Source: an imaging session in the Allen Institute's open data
# A resting visual cortex rings at 3 Hz, and different cells fire when it does

When moving dots appeared before this mouse, its visual cortex usually answered with a smooth rise in activity. On about one trial in five it rang instead. Four visual areas burst together, fell quiet, and burst again, at about three beats per second. The same dots could produce either answer. During ringing, the deeper cells lost half their activity, information about motion built up a tenth of a second late, and a small set of otherwise quiet cells fired on the second beat.

The experiment was built to ask how cortex separates a moving patch from a moving background. It gives a partial answer: most cells followed the background, which was far larger than the patch, and very few fired more when the two conflicted.

## The circuit and the experiment

Primary visual cortex (V1) receives the retina's signals through the thalamus and passes them to a ring of higher areas. Three of these were imaged together with V1: the lateromedial (LM), posteromedial (PM) and rostrolateral (RL) areas. Responses to coherent motion are known to be spread across mouse visual areas, with no single specialist like the primate's area MT (Sit and Goard, 2020).

The mouse, a male of nearly seven months, made the calcium indicator GCaMP6f in its excitatory neurons. Each area was imaged about 11 times a second in an upper plane near 170 µm deep and a lower plane near 275 µm. There were 433 upper and 174 lower cells, 607 in all. The lower cells were larger (16 against 13 µm across) and about three times as active. Their layer was not confirmed.

After receptive-field mapping, gratings and blank screens, the mouse watched 2,024 one-second displays of dots, separated by half a second of darkness. The dots formed a uniform field, a central patch alone, or a patch moving across a background that went another way. The patch was an eighth as wide as the field. Motion was either 100% or 60% coherent, apart from 88 trials of incoherent dots. The displays that filled the screen, 1,628 in all, are called wide-field trials below. There was no task, and the mouse turned its wheel faster than 1 cm/s on only 3% of trials. Responses began almost at the recorded stimulus times, so latencies may be a few hundredths of a second too short.

Here "activity" means firing inferred from calcium transients, and ΔF/F is the change in a cell's fluorescence relative to its baseline. Pupil size, corrected for the light of recent trials, stands in for arousal. All measurements come from this one session.

## 1. Four areas ring in step

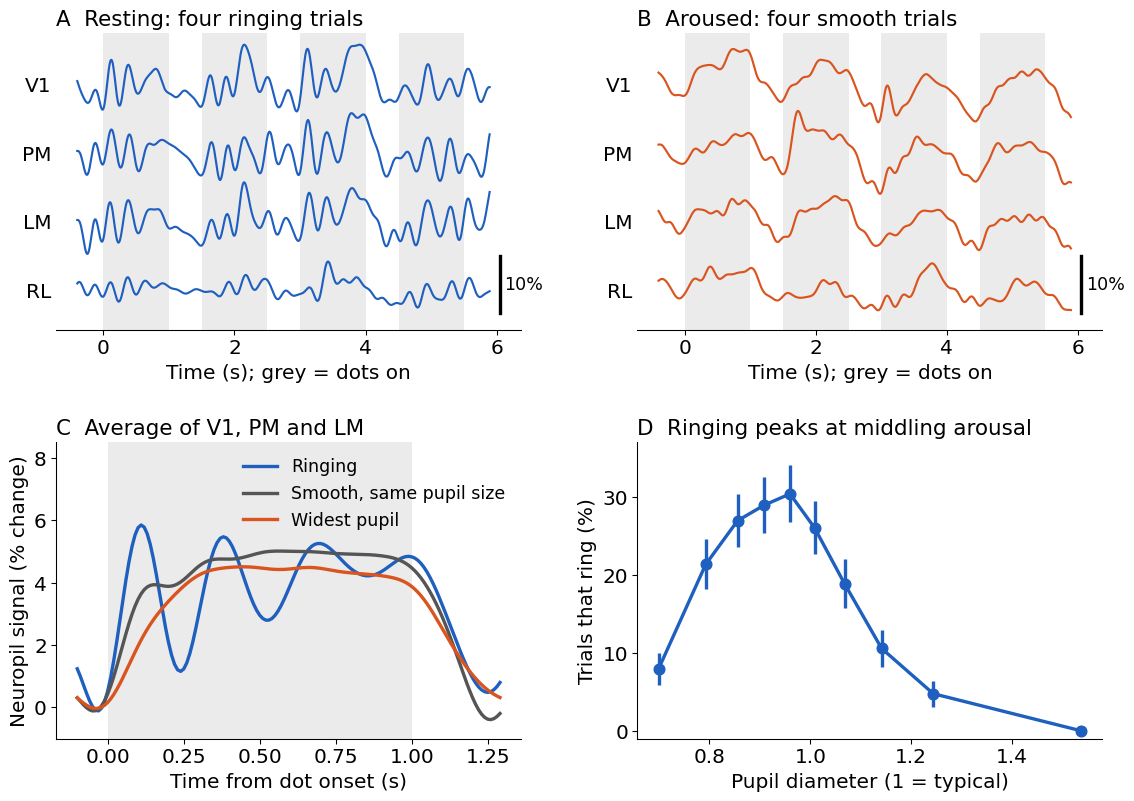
The rhythm was clearest in the neuropil, the mesh of axons and dendrites between cell bodies (panels A to C). On a ringing trial the neuropil peaked 0.11 s after the dots appeared and had lost four fifths of that rise by 0.24 s. It peaked again at 0.38 and 0.70 s. The frequency was about 3.3 Hz, slowing as the beats died away.

The strength of the rhythm varied continuously. A trial counts here as ringing if the rhythm's amplitude exceeded 1% of baseline fluorescence, and as smooth if it stayed below half that. Ringing occurred on 18% of wide-field trials and 34% of trials with the patch alone.

While ringing, V1, PM and LM kept nearly the same phase. Their locking was about 0.86 on a scale of 0 to 1, against 0.51 when different trials were paired, and their average lags were 20 ms or less. RL followed with a little over half the amplitude. A quarter of the cells (157) timed their transients to the rhythm measured in the other areas.

Movement is an unlikely source. Neither the wheel nor the eye shook more on ringing trials, and different cells fired on different beats. Blank screens did bring waves of similar size about a fifth of the time, but those were irregular and had no clear peak at this frequency.

Electrical recordings have described a visually evoked 3–5 Hz oscillation in mouse V1 that makes neurons less responsive (Einstein and colleagues, 2017). Other work ties it to the loop between thalamus and cortex (Nestvogel and McCormick, 2022). This is probably the same rhythm, and a shared thalamic drive would explain why separate areas beat together. One caution is that some mice of this genotype have epileptiform events, though these mostly spare visual cortex (Steinmetz and colleagues, 2017). Imaging alone cannot exclude a contribution from them.

## 2. Ringing belongs to the middle of the arousal range

The cortex did not ring most when the pupil was smallest (panel D above). It rang on 8% of the trials with the narrowest pupils, on 30% at a middling size, and on almost none with the widest. The hump appeared in each third of the session and remained when the wheel was still. The pupil tended to shrink after ringing trials, by 3%, and to widen after smooth ones, by 6%. Ringing therefore seems to mark a cortex that is awake but settling.

The previous stimulus mattered too. When a wide field of dots vanished, the cortex gave a small rebound 0.37 s later, about one cycle before its response to the next display. At middling pupil sizes, the chance of ringing rose from 13% after the weakest rebounds to 50% after the strongest. After a lone patch, whose dimness left the pupil about 40% wider, only 5% of wide-field trials rang.

My guess is that the half-second gap happens to push the loop at the right moment, as one pushes a swing. The rebound might instead just reveal a cortex already prone to ring. Repetition did not build the rhythm up, since ringing fell from 24% of trials in the first third to 14% afterwards.

## 3. During ringing, motion is signalled late and the lower cells fall back

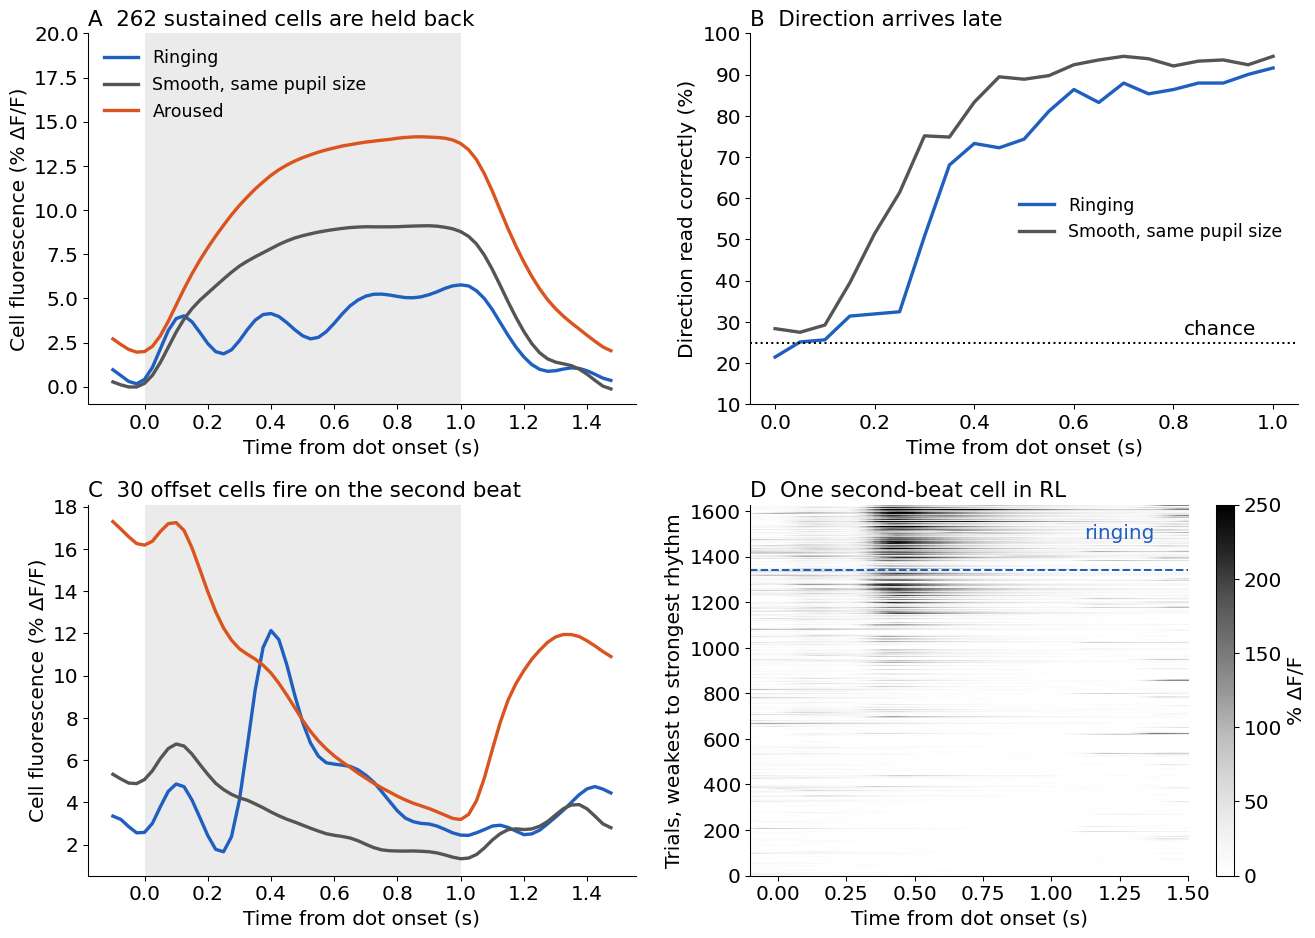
Ringing and smooth trials can be compared at the same pupil size (248 and 449 trials). The 262 cells that fire steadily while dots move began to brighten alike on both. On ringing trials they were then cut off, and over the whole second they gave only 51% of their smooth-trial activity (panel A).

A quarter of a second after onset, the population's fluorescence identified which of four ways the background moved on 61% of smooth trials. On ringing trials it managed 32%, where chance is 25% (panel B). It passed 50% a tenth of a second later than usual, as the second beat began. Given the whole second it nearly caught up, reaching 93% against 99%. The first beat did carry some direction: inferred firing at that time gave 43% correct, against 58% on smooth trials.

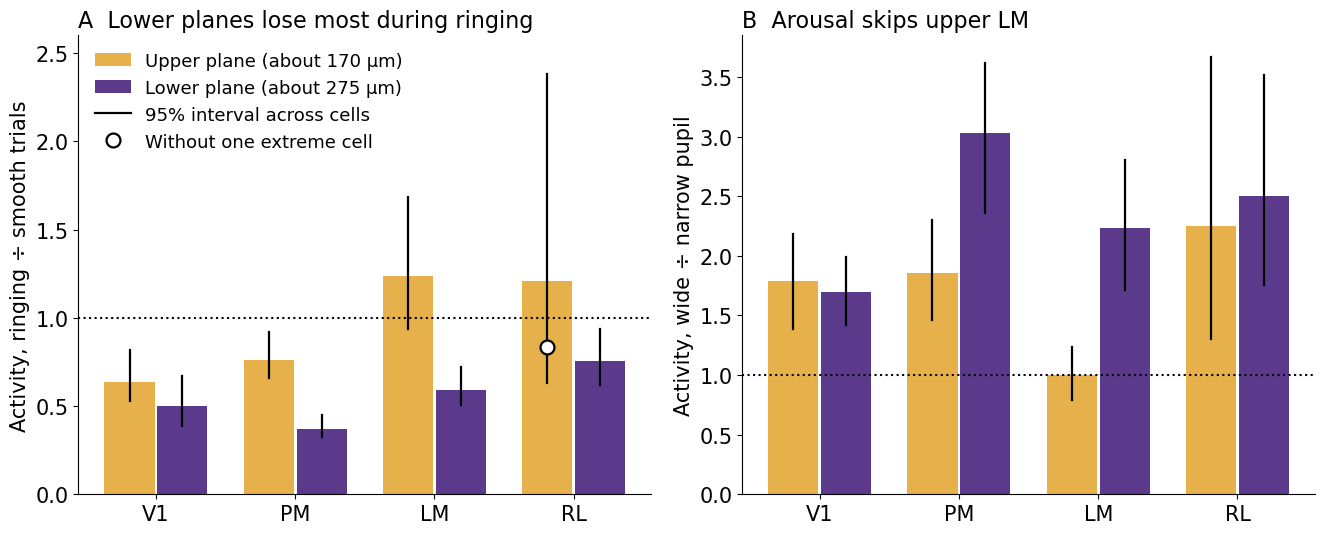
The loss fell mainly on the lower planes (panel A of this figure). Lower cells kept 49% of their activity, while upper cells kept 84%. Nearly half of the lower cells (48%) were reliably suppressed, against 9% of the upper cells. Lower PM lost the most, and upper V1 lost about a third. Upper LM, if anything, gained. The gain in upper RL came from a single cell, without which that plane lost 17%.

The depth difference held in each third of the session and with the wheel still. Much of it went with how often cells fired: about 100 lower cells kept 51%, and upper cells that fired equally often kept 63%. Some of the loss may reflect falling arousal and not the rhythm itself. Lower cells were already 30% less active just before a ringing trial began, and allowing for the pupil's next change raised their share from about 49% to 59%.

A plausible mechanism is that each pause withdraws the steady excitation on which the most active cells depend. Sparsely firing upper cells may need a synchronous volley to reach threshold, and each beat supplies one.

## 4. The second beat has its own cells

The second beat was not simply a repeat of the first. On ringing trials, 37 cells at least doubled their firing on the first beat and 43 at least tripled it on the second. Six belonged to both groups. First-beat cells often fired again more weakly, but second-beat cells typically fired five times more on the second beat than on the first. They occurred in all four areas, and 37 of the 43 lay in the upper planes.

Some of them had another role in the aroused mouse: they fired just after the dots disappeared. Such offset cells made up 33% of the second-beat group and 3% of all other cells. The 30 offset cells, identified on aroused trials alone, fired two to five times more at the time of the second beat if the cortex rang, depending on how the group was drawn (panel C of the second figure). They gave an offset-like signal while the dots were still on the screen.

The most extreme second-beat cell was the one that lifted upper RL (panel D of that figure). It gave a large transient near 0.4 s on 45% of ringing trials, on 2% of smooth trials, and on none of the widest-pupil trials. The direction of the dots made no difference to it. An upper LM cell fired on half of the ringing trials with a lone patch and on 1% of the smooth ones. Averaged over all trials, both would pass for unreliable visual cells with long latencies.

I suspect these cells fire on release from inhibition, or are driven by thalamic cells that do. For such a cell, the pause in the rhythm and the end of a stimulus would be much the same event. This cannot be the whole account, because two thirds of second-beat cells had no detectable offset response.

## 5. Arousal lifts every plane but upper LM

From the narrowest to the widest fifth of pupil sizes, activity during the dots rose 3.0-fold in lower PM and 2.2-fold in lower LM (panel B of the third figure). Upper LM, about 100 µm above, did not change: its ratio was 1.0, with a 95% interval across cells of 0.8 to 1.2. With the wheel still, the three ratios were 2.6, 1.8 and 1.0. V1 showed no depth difference, rising 1.8-fold above and 1.7-fold below. Upper PM and both RL planes roughly doubled or more.

Lower cells were the better gauge of the animal's state. Fifty of them, chosen at random, predicted 43% of the variance in pupil size on held-out trials. Fifty upper cells predicted 23%. Among cells that fired equally often, the gap narrowed to 37% against 31%. For the direction of motion, random lower and upper sets did about equally well (64% and 69% correct).

Upper LM is not always indifferent to arousal. During receptive-field mapping its activity rose 1.5-fold with the pupil. Its flat response to dots may be a balance of two effects, with arousal adding steady drive while removing the onset burst. That burst was about halved in upper LM when the pupil was wide. The rise elsewhere probably reflects neuromodulators such as acetylcholine and noradrenaline, which were not measured.

## 6. Cells follow the background and favour agreement

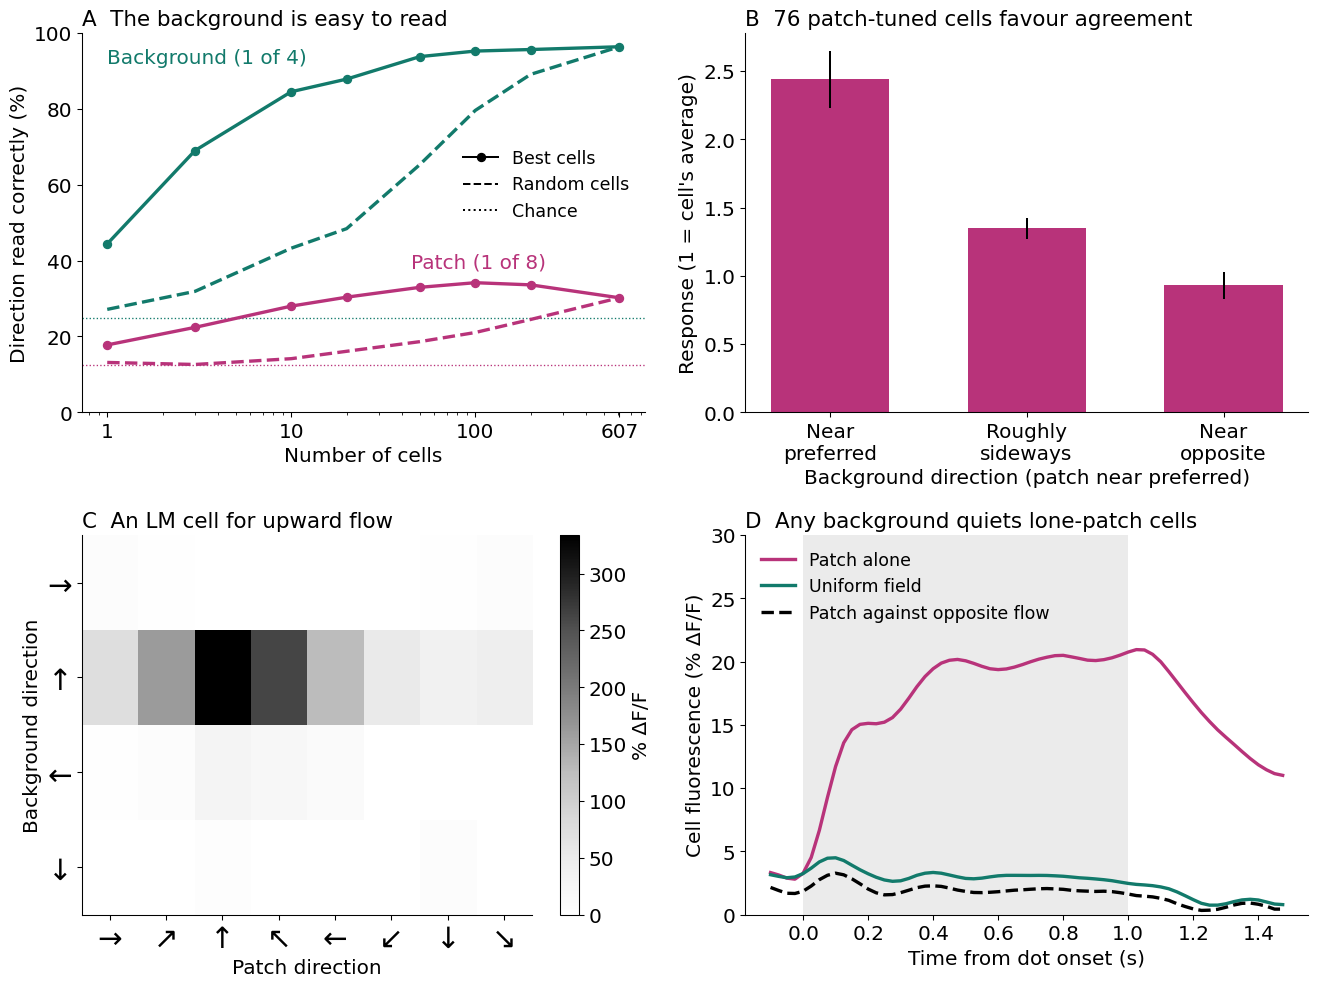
When patch and background moved differently, 337 cells (56%) were tuned to the background's direction and 76 (13%) to the patch's. All but three of the patch-tuned cells lay in V1 or LM, whose receptive fields were closest to the patch.

The whole population identified the background's direction, one of four, on 96% of held-out trials (panel A). The ten best cells reached 84%, and 100 random cells reached 80%. The patch's direction, one of eight, was read on only 30% of trials, compared with 82% for a uniform field moving in one of eight directions. A lone patch was also read poorly (28%), so its size and position, more than the background, set this limit. Background tuning survived removal of the local neuropil signal. The eyes drifted with the background, but the readout was still 95% correct on the trials with the least drift.

A circuit built to detect moving objects should fire more when the patch opposes its background. These cells mostly did the reverse. With the patch moving their preferred way, patch-tuned cells responded 2.6 times more when the background roughly agreed than when it opposed (panel B). A conflicting patch lowered the response of 69 cells and raised that of only 13, where chance would give about three of each. An opposing patch cut total activity by 36% in upper V1 and 42% in upper LM, much of it in a few strongly driven cells. Even a patch only 45° off the background's direction cut about 20%, so its edge, absent from uniform fields, may contribute.

One upper LM cell needed agreement almost absolutely (panel C). Fully coherent upward flow drove it to 334% ΔF/F. An upward patch alone gave 17%, and incoherent dots gave 6%. Reversing only the small patch within the upward flow cut its response to 37%, about a ninth.

No special mechanism is required. Receptive fields in V1 and LM were centred about 20° from the middle of the screen, so many probably straddled the patch's edge. A cell that sums like-directed inputs across that edge and then applies a threshold would behave this way. The result fits the finding that mice, unlike primates, are poor at picking out figures by opposing motion (Luongo and colleagues, 2023). A larger or better-centred patch might still reveal more cells that signal conflict.

## 7. Other cells report a patch only when it is alone

Seventy cells (12%) responded more to the lone patch than to a screen full of dots. They were most common in upper LM, where they made up 22% of cells. Those with mapped receptive fields lay nearer the patch than other cells did, at a median 14° from the centre against 25°. Only nine were tuned to direction.

Any background quieted them (panel D). On held-out trials, a uniform field left about 18% of their lone-patch response. A background moving opposite to the patch left about 13%, and a field of incoherent dots about 9%. Most were not simply responding to darkness, since a black screen left the group about as quiet as the uniform field did.

These cells signal that something small is present in an otherwise empty scene, and motion contrast does not bring them back. Somatostatin interneurons are known to pool activity over wide regions and suppress responses to large stimuli (Adesnik and colleagues, 2012), and they are a likely cause. The full field was also brighter than the patch, so suppression by overall light may contribute.

## 8. Shared variability is weak and runs through the busiest cells

Activity varied from trial to trial almost independently across cells. For repeats of the same stimulus, the mean correlation was 0.015 within a plane and 0.008 between areas. The strongest shared pattern held only 2.2% of the variance. It rose with the pupil (correlation 0.52) and fell with ringing (−0.39).

Lower cells in different areas were more correlated (0.021) than upper cells in different areas (0.006). This followed how often cells fired more than their depth. Upper cells that fired as often as lower ones were nearly as coupled across areas (0.019), and at both depths such cells were more correlated within their own plane (about 0.03). Removing the effects of arousal, ringing, movement and slow drift nearly halved the lower cells' long-range coupling. Much of what binds them is therefore a common state.

One link, picked from about 140,000 pairs, was far more specific. An upper V1 cell and a lower LM cell, both responding best to downward flow, fluctuated together with a correlation of 0.42 after those same adjustments. The link held in both halves of the trials. It also appeared on blank screens (0.47), although that figure rests on a handful of transients. The two cells may belong to a small group that spans both areas and shares input according to preferred direction. Across the population, such a preference was present but faint: cells in different areas correlated at 0.010 if they preferred the same direction and at about 0.006 if they did not.

